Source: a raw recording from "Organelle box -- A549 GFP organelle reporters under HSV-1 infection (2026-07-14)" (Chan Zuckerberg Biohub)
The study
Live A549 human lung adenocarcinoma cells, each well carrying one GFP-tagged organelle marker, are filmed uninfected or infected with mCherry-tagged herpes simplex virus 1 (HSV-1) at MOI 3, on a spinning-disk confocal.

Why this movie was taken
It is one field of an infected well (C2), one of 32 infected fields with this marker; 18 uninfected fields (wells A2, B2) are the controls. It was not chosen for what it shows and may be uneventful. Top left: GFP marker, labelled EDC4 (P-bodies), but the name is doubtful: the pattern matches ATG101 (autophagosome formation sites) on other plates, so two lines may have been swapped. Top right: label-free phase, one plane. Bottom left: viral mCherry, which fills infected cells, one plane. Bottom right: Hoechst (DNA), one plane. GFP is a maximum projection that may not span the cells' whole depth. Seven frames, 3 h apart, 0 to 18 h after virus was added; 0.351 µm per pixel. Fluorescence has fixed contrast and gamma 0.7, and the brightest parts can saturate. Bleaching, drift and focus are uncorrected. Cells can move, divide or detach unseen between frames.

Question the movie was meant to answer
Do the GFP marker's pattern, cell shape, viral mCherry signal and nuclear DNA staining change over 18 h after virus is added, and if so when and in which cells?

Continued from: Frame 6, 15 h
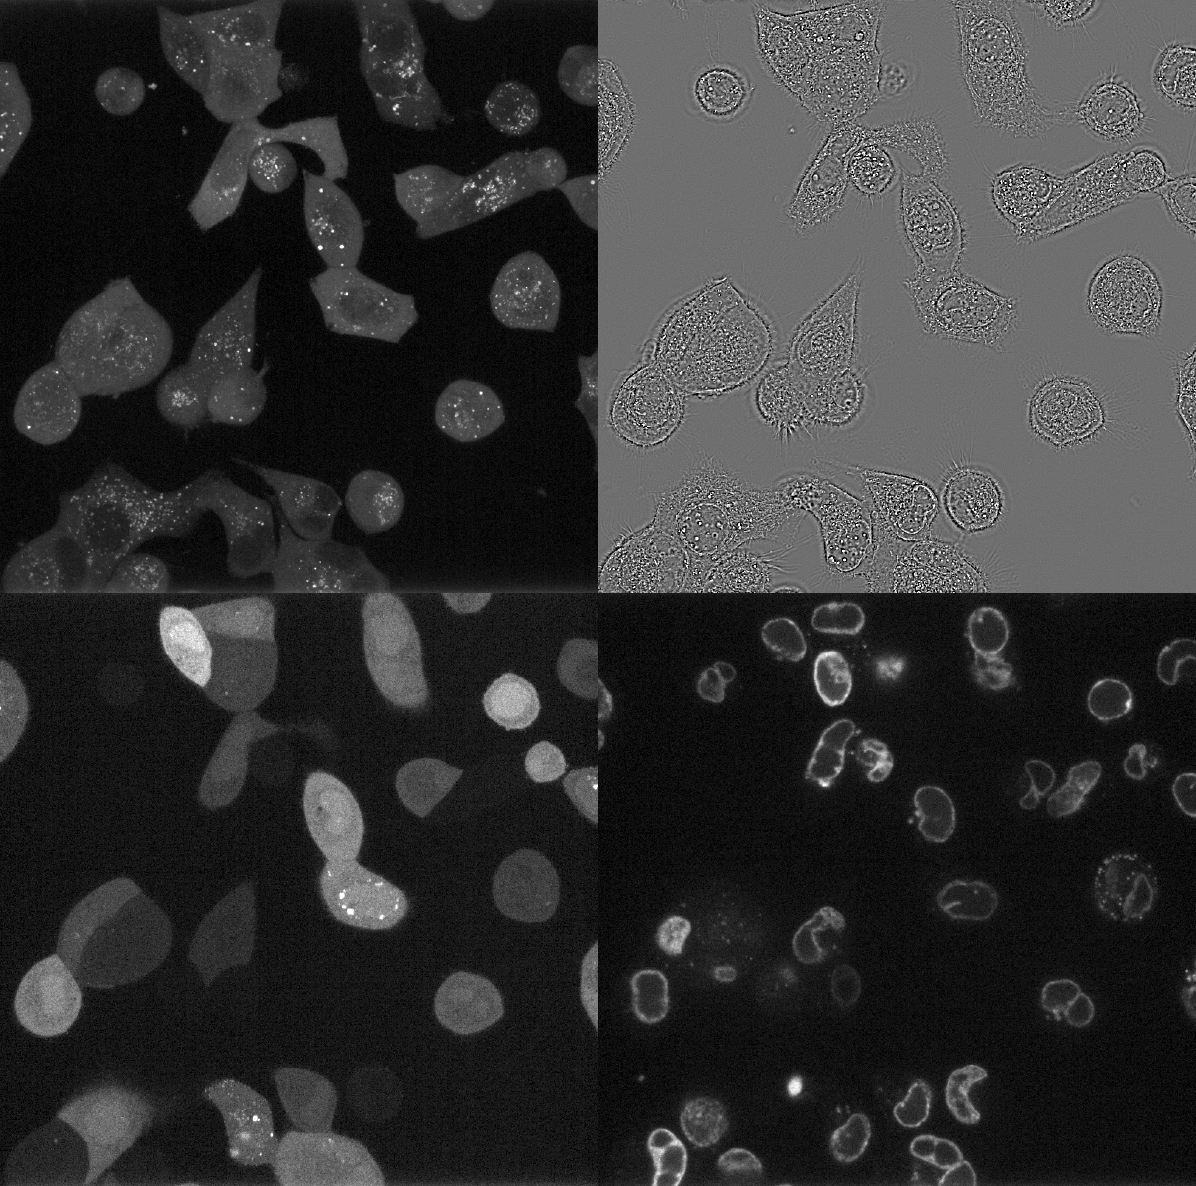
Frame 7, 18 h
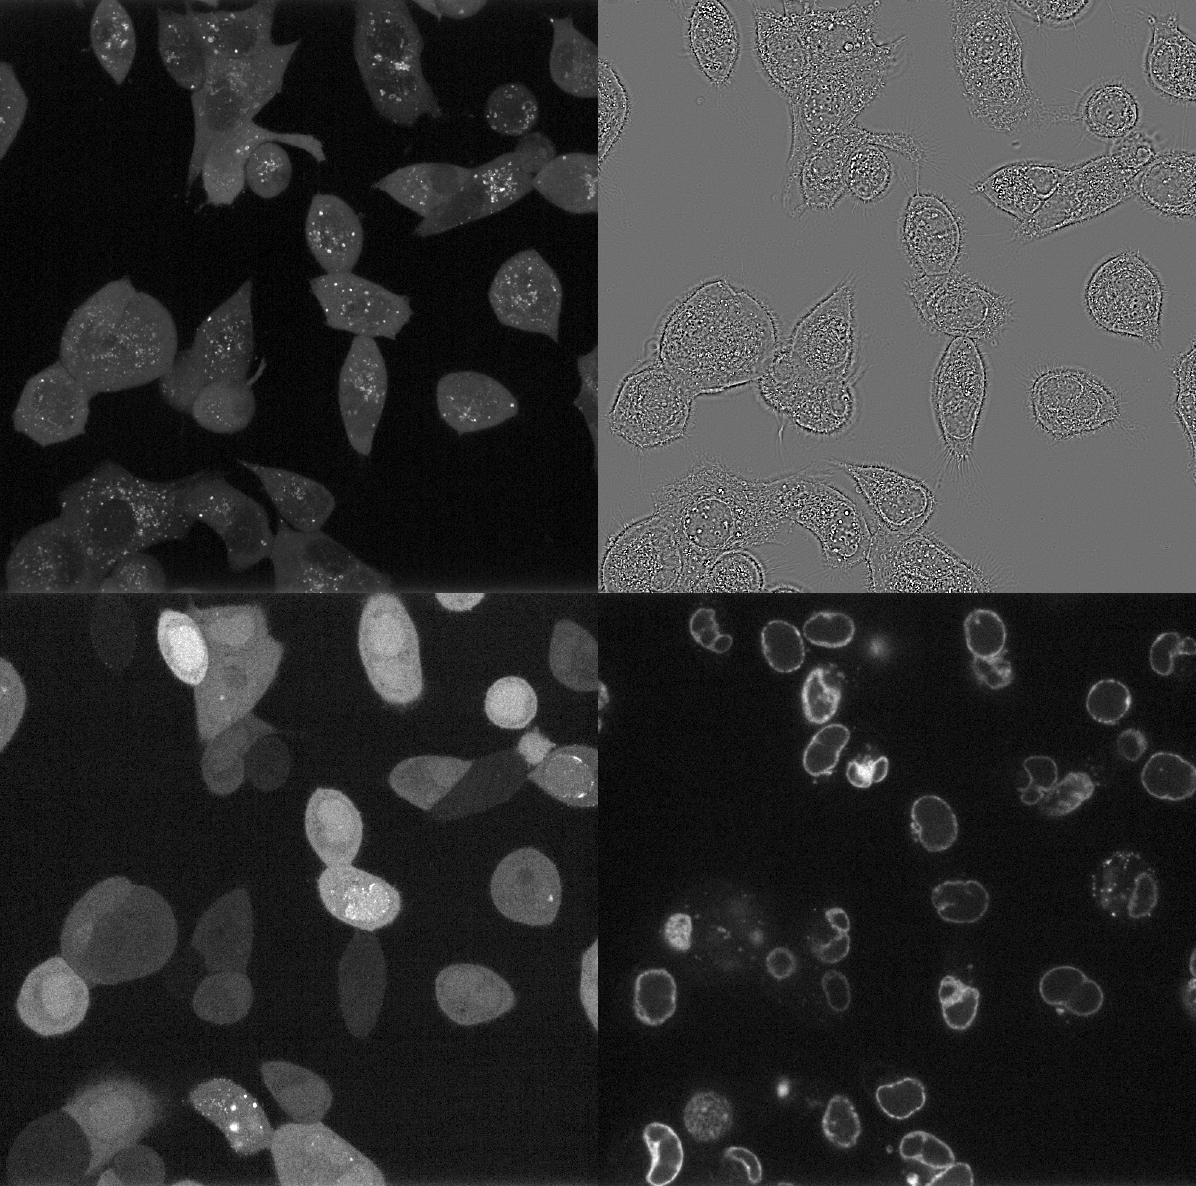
Nearly every cell in view makes viral mCherry, so late infections are brightening rather than a new phase beginning. The small cell beside the lower-left island has brightened about fourfold, and the weakly positive round upper-left cell has stretched into a spindle. The upper-right elongated cell also rises about fourfold but stays dimmer than its neighbours, its nucleus still filled.

Rounding is not uniformly progressive: the isolated cell has tapered again around an enlarged, emptied nucleus, but covers only about 520 µm², against 860 at 12 h, so it has not re-spread. The lower round cell, judging by its nucleus, has probably elongated and moved up against the oval cell's neighbour. The bright upper-right cell stays round.

In the upper cluster, the sharp mCherry step between two neighbours has vanished: the dimmer cell rose about 2.5-fold to match its barely changed partner, although their nuclei still differ. Simple catching up is possible; mixing after viral fusion is plausible but unproven.

The oval cell's neighbour has exchanged discrete mCherry bodies at the nuclear rim for finer patches inside the nuclear outline, and its nuclear mCherry, equal to the cytoplasm's at 15 h, is now about 1.5 times higher. This looks like nuclear accumulation, perhaps at viral assemblies or aggregates. GFP puncta persist in infected cells without a common response, leaving the marker's identity unresolved.

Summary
These A549 cells took up HSV-1, and its gene expression advanced at a different pace in each cell, as known from single-cell work [PMC6570482]. No cell showed mCherry at 0 or 3 h; weak signal appeared in about seven by 6 h, fifteen by 9 h, twenty-five by 12 h and nearly all by 15 to 18 h. At MOI 3 random entry should infect about 95% of cells, so late positives could be slow first infections, although spread between cells isn't excluded.

Many nuclei enlarged and their DNA moved to the rim: first the isolated cell's at 6 h, then most by 15 to 18 h. Viral replication compartments probably filled the interior [PMC6832731], but no viral marker shows them.

The flat island drew in from 3 h and broke up by 6 h; covered area fell from 69% to 38%, mostly before 9 h. Three uninfected fields instead spread, reaching 79 to 96%, so contraction belongs to the virus-treated culture although it runs ahead of the reporter.

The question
Largely answered. Viral mCherry clearly changes: absent at 0 and 3 h, first seen at 6 h, nearly universal by 15 to 18 h, and absent throughout the uninfected fields. Nuclear DNA redistributes from 6 h, most convincingly in the oval island cell (9 h), and in most nuclei by 15 to 18 h, with no such shift in uninfected fields; a few positive cells keep textured or filled nuclei, some perhaps through focus. Cell shape changes from 3 h, before the reporter and not cell by cell with it. Two other infected fields also contract; early infection is the likely cause, but a mock inoculum would be needed to exclude other effects. GFP puncta persist and vary between cells without a shared pattern, but fewer are resolved per field here while uninfected fields roughly hold their number; contraction, overlap and cell loss may explain this. Nuclear shadows fade from 3 h (nuclear-to-surrounding signal about 0.6 to 0.9) but not in uninfected cells, so bleaching isn't the cause; thickening or real entry could be. Diffuse GFP falls about 28%, against at most 20% in uninfected fields, so bleaching could explain much of it.

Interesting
1. Bright mCherry bodies form along the nuclear rim of the oval cell's neighbour by 15 h and give way to patches inside its nucleus by 18 h, as nuclear mCherry rises to about 1.5 times the cytoplasm's; a curved cell in the lower group keeps discrete bodies. They could be aggregates, lysosomes (the earlier bodies) or viral assembly sites. The change is clear, its identity uncertain. Test: stain for LAMP1, a capsid protein and lamin, with faster imaging in depth.

2. mCherry steps disappear between two pairs of neighbours: the outlying pair (one compartment positive at 12 h, both equal with no inner border at 15 h) and the upper cluster (15 to 18 h). The left-hand pair keeps its step. Viral glycoproteins may have fused the cells, or the dimmer cells caught up. Syncytia usually reflect viral mutations or altered host signalling [PMC5962101], so fusion has low to moderate confidence. Test: a membrane marker, photobleaching across the border, or fusion-blocking antibody.

3. The elongated upper-right cell lags: just positive at 15 h, about fourfold brighter at 18 h but still dim, with a filled nucleus beside brighter neighbours. It may have been infected late or be slowing the virus. Moderately sure it lags, unsure why. Test: longer imaging, then ICP4, ICP8 and PML staining.

